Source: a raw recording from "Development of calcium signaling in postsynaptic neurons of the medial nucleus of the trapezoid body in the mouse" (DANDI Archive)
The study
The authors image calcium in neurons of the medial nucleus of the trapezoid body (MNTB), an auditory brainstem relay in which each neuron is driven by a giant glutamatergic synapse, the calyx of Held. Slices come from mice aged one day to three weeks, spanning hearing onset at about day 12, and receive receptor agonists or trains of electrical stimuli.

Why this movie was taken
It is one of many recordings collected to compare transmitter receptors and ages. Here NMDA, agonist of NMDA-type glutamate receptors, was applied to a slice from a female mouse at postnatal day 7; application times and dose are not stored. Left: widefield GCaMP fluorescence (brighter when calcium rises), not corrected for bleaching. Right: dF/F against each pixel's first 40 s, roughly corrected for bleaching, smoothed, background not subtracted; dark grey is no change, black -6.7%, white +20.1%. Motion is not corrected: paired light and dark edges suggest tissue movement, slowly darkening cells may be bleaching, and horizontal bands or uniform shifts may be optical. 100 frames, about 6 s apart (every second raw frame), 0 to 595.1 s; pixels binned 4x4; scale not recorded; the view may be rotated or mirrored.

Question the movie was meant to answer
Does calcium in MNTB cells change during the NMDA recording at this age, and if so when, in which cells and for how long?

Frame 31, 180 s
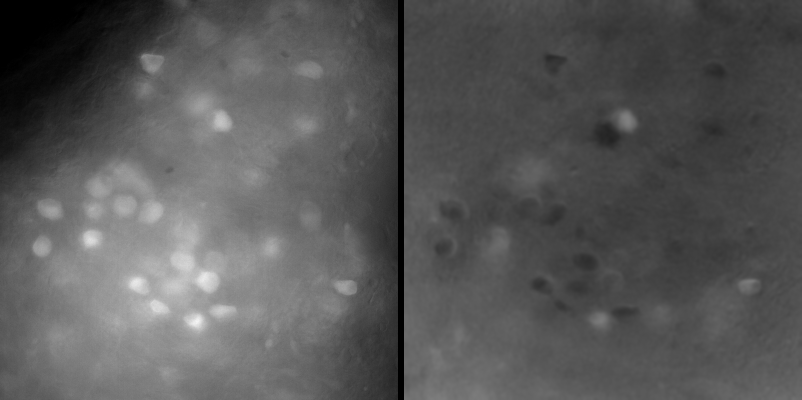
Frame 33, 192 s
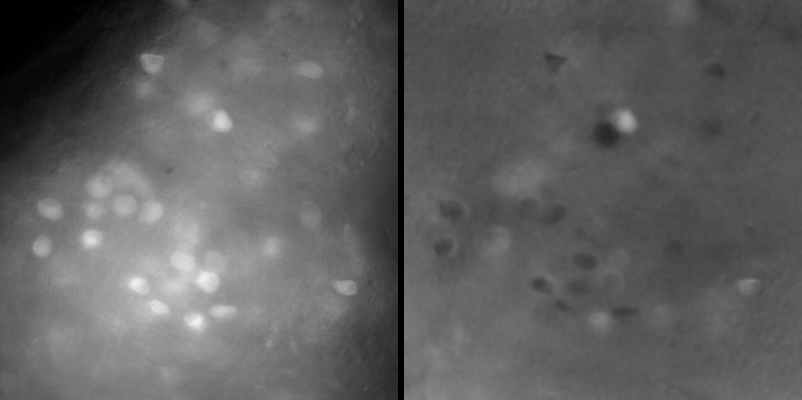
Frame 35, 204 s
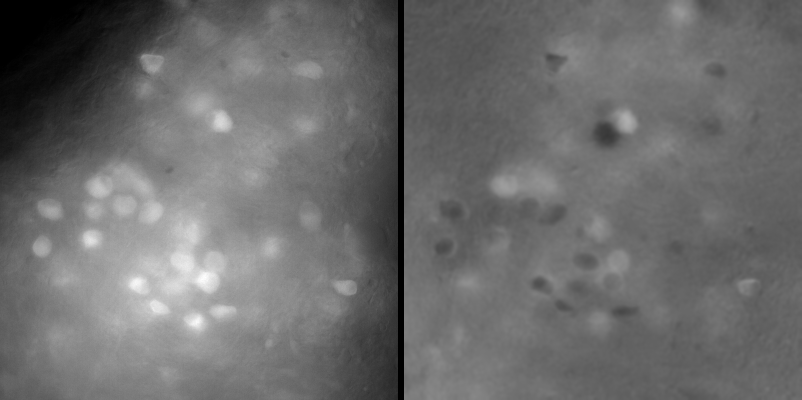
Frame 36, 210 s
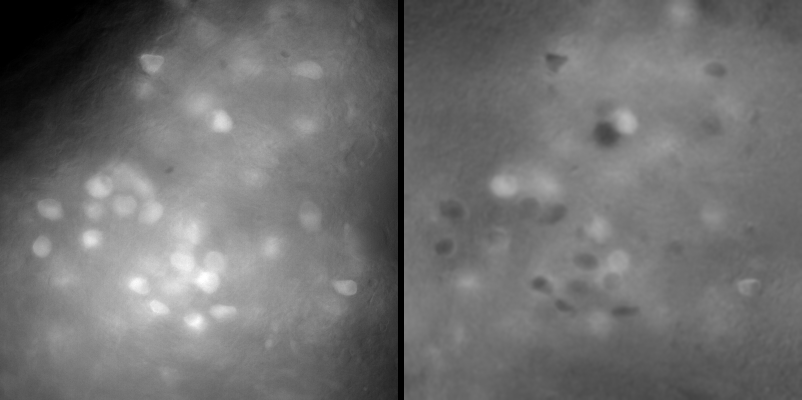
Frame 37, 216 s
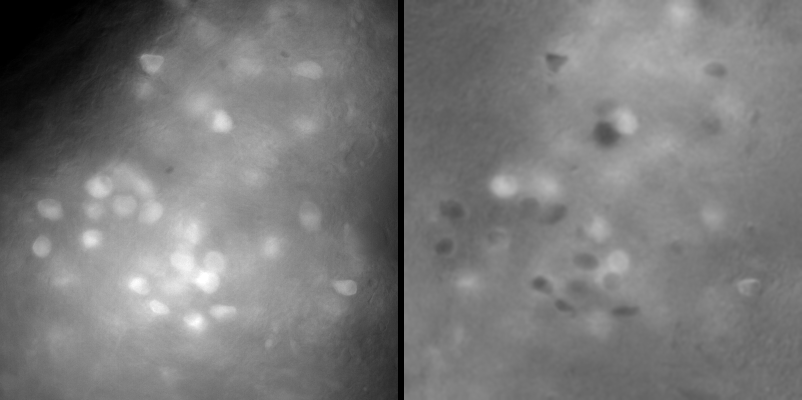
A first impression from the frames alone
One soma loses its fluorescence just before its touching neighbour jumps in calcium. Seen: the blurred soma begins to darken at about 168 s. The touching sharp neuron lightens slightly by 174 s and jumps at 180 s. This is well before the surrounding upper tissue rises strongly (about 204 s onward), so the jump is early for its location. The blurred soma never recovers. Inference: the two events may be linked. A cell losing membrane integrity could release potassium, glutamate or ATP onto its neighbour, relieving magnesium block there and so boosting any NMDA response. A coincidence of two independent NMDA effects, or a small local shift in focus, is also possible. A lateral shift alone is a poor fit, because the sharp neuron's signal later decays while the dark soma stays dark.

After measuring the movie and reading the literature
A cell fades as its neighbour's calcium rises
When a glutamate-like drug reached this newborn mouse brain slice, one of 52 bright nerve cells permanently lost its glow within seconds of the cell touching it lighting up, but five cells with no fading neighbour lit up even earlier, so nothing shows that the one event caused the other.

What cannot be settled comes first: with one image every 6 s, and no dead-cell dye or focus stack, neither the order of the two events nor the cause of the fading can be proved.

NMDA opens calcium-permeable receptors in these young auditory brainstem neurons; the paper reports a mean rise of about 33% at this age. The first reader saw one blurred cell body fade just before the sharp cell touching it lit up, and proposed that the failing cell excited its neighbour.

The fading is real. The blurred soma's contrast over its surroundings holds near 490 raw units until 156 s, then falls with a time constant of about 41 s to zero and never returns. It is 1 of 52 bright somata to do so; the next worst keeps 63%. The touching neuron stays equally sharp and the fading soma narrows rather than widens, so focus is a poor explanation, although slow tissue drift does reverse at this time. Raw brightness stays flat because light from responding tissue replaces what is lost. Leakage through a failed membrane is inference.

The order is not resolved. At 168 s the loss is 13 baseline standard deviations down and the neighbour 15 up; at 162 s both are marginal, with a hint that the loss leads by up to one sample. The rise is larger on the neighbour's far side. Binning and depth blur could not create a permanent loss, but taking every second raw frame could hide its order, and glare from the neighbour could exaggerate its early slope.

The neighbour leads its surrounding neuropil by 30 s but is sixth of 23 responders. Five others, none beside a lost soma, start at 150-156 s. Early response needs no dying partner.

A second NMDA recording from this animal has two complete losses among 59 somata, from about 430 and 474 s. Neither is accompanied by a neighbour's rise, but only one has a touching neighbour, and NMDA may have been leaving. One of these somata had shown a slow relative rise earlier, so failing cells need not be silent beforehand. Against my reading, two partial fades at drug arrival in that movie lie about 28 and 32 px from early responders; I did not test these, and glare could explain them. Two movies show no comparable loss and two could not be judged.

The best account, about 70%, is a common trigger: arriving NMDA excites one neuron early and coincides with the failure of a weak cell beside it. Injured GCaMP-filled neurons are known from neonatal slices (PMC11232372). The source paper, in the parts read, does not mention fading cells. The practical point is that a cell can lose indicator mid-recording and would bias an averaged trace.

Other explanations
1. The failing cell triggers or boosts its touching neighbour (first reader), about 12%. For: contact; onsets within 6 s; a large, locally early response; a hint that the loss starts one sample earlier; and, in rec_16244127, early responders (lead 18 s, about 2nd of 41; lead 12 s) about 28 and 32 px from two partially fading somata, although glare from those responders could itself create such partial drops. Against: the order is unresolved, the rise is larger on the far side, five earlier responders have no failing neighbour, and the one touching neighbour of a later complete loss did not respond (late in the record). The upper adjacent soma shows no visible jump, though a threshold on its falling baseline flags 168 s.
2. A shared local cause or reverse direction (swelling, or the active neighbour harming the weak cell), about 10%. For: drift reverses at about 162 s. Against: gradual reversal; 51 of 52 somata were not lost.
3. Focus or movement of the blurred soma, about 5%. For: the drift reversal. Against: stable sharpness, narrowing width, 1 of 52 affected.
4. Bleaching or additive haze alone, under 2%: 51 of 52 keep at least 63% under the same light.
5. Quenching or a calcium fall in a living cell, a few per cent: total disappearance without recovery for 7 min argues against it.

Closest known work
Nearest, opened: PMC11232372, neonatal (P8-12) acute slices with GCaMP6s and propidium iodide. GCaMP-filled, calcium-overloaded neurons correlate with dying cells, concentrate near the surface and do not take part in stimulus-evoked activity. Same: neonatal slice, GCaMP, injured cells. Different: neocortex; in the passages read, no timed loss of indicator and no neighbour test. Left as new: only timed, complete loss of GCaMP contrast in 3 somata (1 in this movie, 2 in another of the same animal) of MNTB.
Not opened: PMC6274492 (laser ablation of single neurons in vitro and network activity); PMC9259542 (review of spreading depolarization versus glutamate); PMC4368532 (NMDA insult in slice culture with a FRET sensor). My ten searches found no paper on a failing MNTB neuron exciting its neighbour; keyword searches of titles and abstracts are a weak basis for absence.

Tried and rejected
First gamma assumption (1.2) rejected for 1/1.2 by comparison with the right panel. Opposite shift sign rejected by correlation. Three-Gaussian fit of the fading soma fails after 216 s (parameters at bounds), so widths are quoted up to 192 s only. The 2% onset map is affected by horizontal light bands, so single cells were judged by contrast over local rings. Large drops listed for rec_16244255 and rec_16244267 were not counted: dim cells in blurring fields.

